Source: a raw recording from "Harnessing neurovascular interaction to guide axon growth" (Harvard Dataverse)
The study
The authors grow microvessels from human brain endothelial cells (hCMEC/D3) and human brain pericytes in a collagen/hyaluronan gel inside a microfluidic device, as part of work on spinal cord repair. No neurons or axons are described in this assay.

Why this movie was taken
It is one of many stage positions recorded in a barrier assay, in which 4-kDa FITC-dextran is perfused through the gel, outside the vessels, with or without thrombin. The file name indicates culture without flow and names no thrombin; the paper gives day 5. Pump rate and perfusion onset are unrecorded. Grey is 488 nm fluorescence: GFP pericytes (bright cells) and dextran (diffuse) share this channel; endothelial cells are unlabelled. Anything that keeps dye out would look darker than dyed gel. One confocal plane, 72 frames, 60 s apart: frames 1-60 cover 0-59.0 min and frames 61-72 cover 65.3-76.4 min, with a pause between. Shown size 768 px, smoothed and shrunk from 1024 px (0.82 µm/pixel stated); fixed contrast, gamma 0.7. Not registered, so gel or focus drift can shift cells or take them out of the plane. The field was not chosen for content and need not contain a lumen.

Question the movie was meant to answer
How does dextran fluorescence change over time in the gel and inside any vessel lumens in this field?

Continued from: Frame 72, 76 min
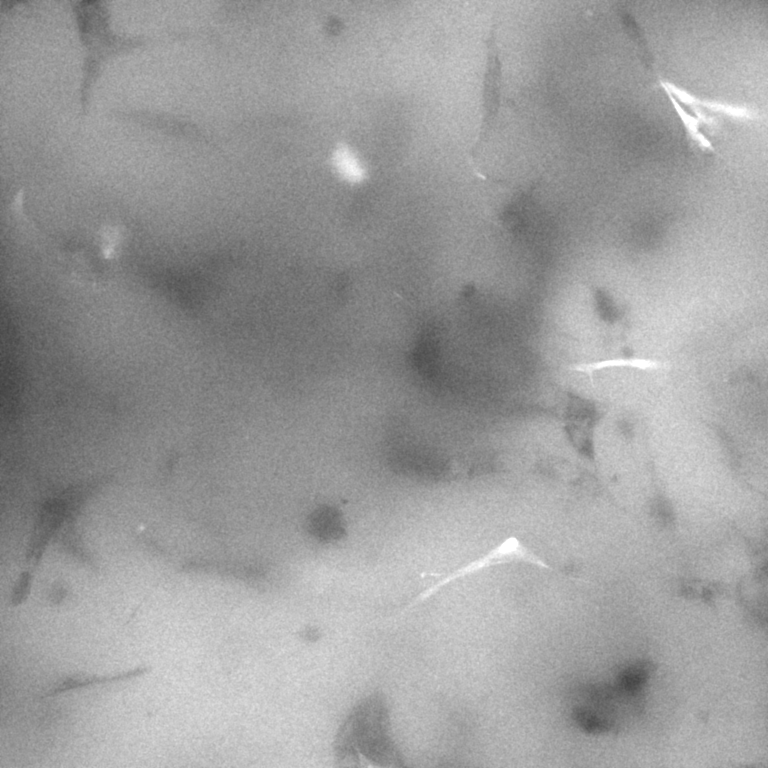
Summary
In this culture, brain endothelial cells and GFP pericytes share a collagen/hyaluronan gel. Small dextran can move through the gel's pores, but intact membranes, and in a sealed vessel endothelial junctions, should hold it back. At 0 min the gel was faint and spread pericytes dominated. Dextran then loaded the matrix from the lower left, reaching half its 59-min level there at about 12 min and at the upper right at about 20 min. Gain was fastest to about 13 min and slowed progressively afterwards; it was still 3-6% over the last nine minutes before the pause, stepped up 5-8% across the pause, and then stopped. A broad mid-field zone rose in step with its surroundings but stayed at about half the brightness beyond a fixed edge, which favours obstruction in or near the plane over slow filling. Dye-excluding cells emerged as silhouettes and stayed dark in steady proportion to the gel, consistent with intact membranes. Faint pericyte processes faded as dye rose around them. Later, the lower pericyte's left arm dimmed beyond that effect and the upper-right pericyte's forked end lost one point, by retraction or a slow tilt out of the plane.

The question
The movie answers partly. For the gel, it answers well in relative terms: dextran signal rises strongly and unevenly to about 22 min, ever more slowly to 59 min, once more during the pause, and not at all from 65 to 76 min. Unknown perfusion onset and pump rate and uncalibrated intensity prevent estimating a diffusion rate or concentration, and the abrupt stop after the pause may reflect the supply as much as true balance. For lumens, it does not answer. No frame shows a clear continuous cell-lined wall around a separate interior. The dark-rimmed body below the mid-right pericyte has a pale middle that fills at the same time as the gel beside it (half-level at about 17 min in both), so it is a thin or branched cell, or a space open to the gel, rather than a sealed lumen. Junctional leak cannot be judged, and the near-plateau is not evidence of barrier function.

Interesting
1. Some silhouettes are probably dim pericytes. The arm rising from the upper-right pericyte is GFP-positive at 0 min, yet a dark body occupies that place later. Faint and bright processes lose similar contrast for each rise in dye to about 30 min, as expected if they exclude dextran, so dye can hide weak GFP and "unlabelled" was too firm. Moderately sure. Test with a differently coloured dextran plus endothelial and pericyte markers.

2. Pericyte ends may be withdrawing. The left point of the upper-right pericyte's lower end recedes about 10 µm by 49 min, and the lower pericyte's left arm fades from about 40 min on; an overlapping recording also shows this cell's outer left arm dimming while its body stays bright. Low to moderate confidence, since tilt or bleaching could contribute. Test with z-stacks and a contractility inhibitor.

3. The gel deforms slowly. From 22 to 75 min, far-left cells shift outward by 7-8 µm, central ones by about 3-5 µm and right-edge ones by 2 µm or less, mostly before the pause. Swelling, perfusion pressure or cell traction could cause this. Moderately sure of the movement, not of its cause. Test with embedded beads.

4. The mid-field zone's edge could mark a vessel or cell cluster just outside the plane, or denser matrix. Shading is unlikely: where a neighbouring recording overlaps this field's lower part, the gel pattern follows the sample, not the camera. Low confidence on cause. Test with z-stacks, endothelial staining and matrix imaging.

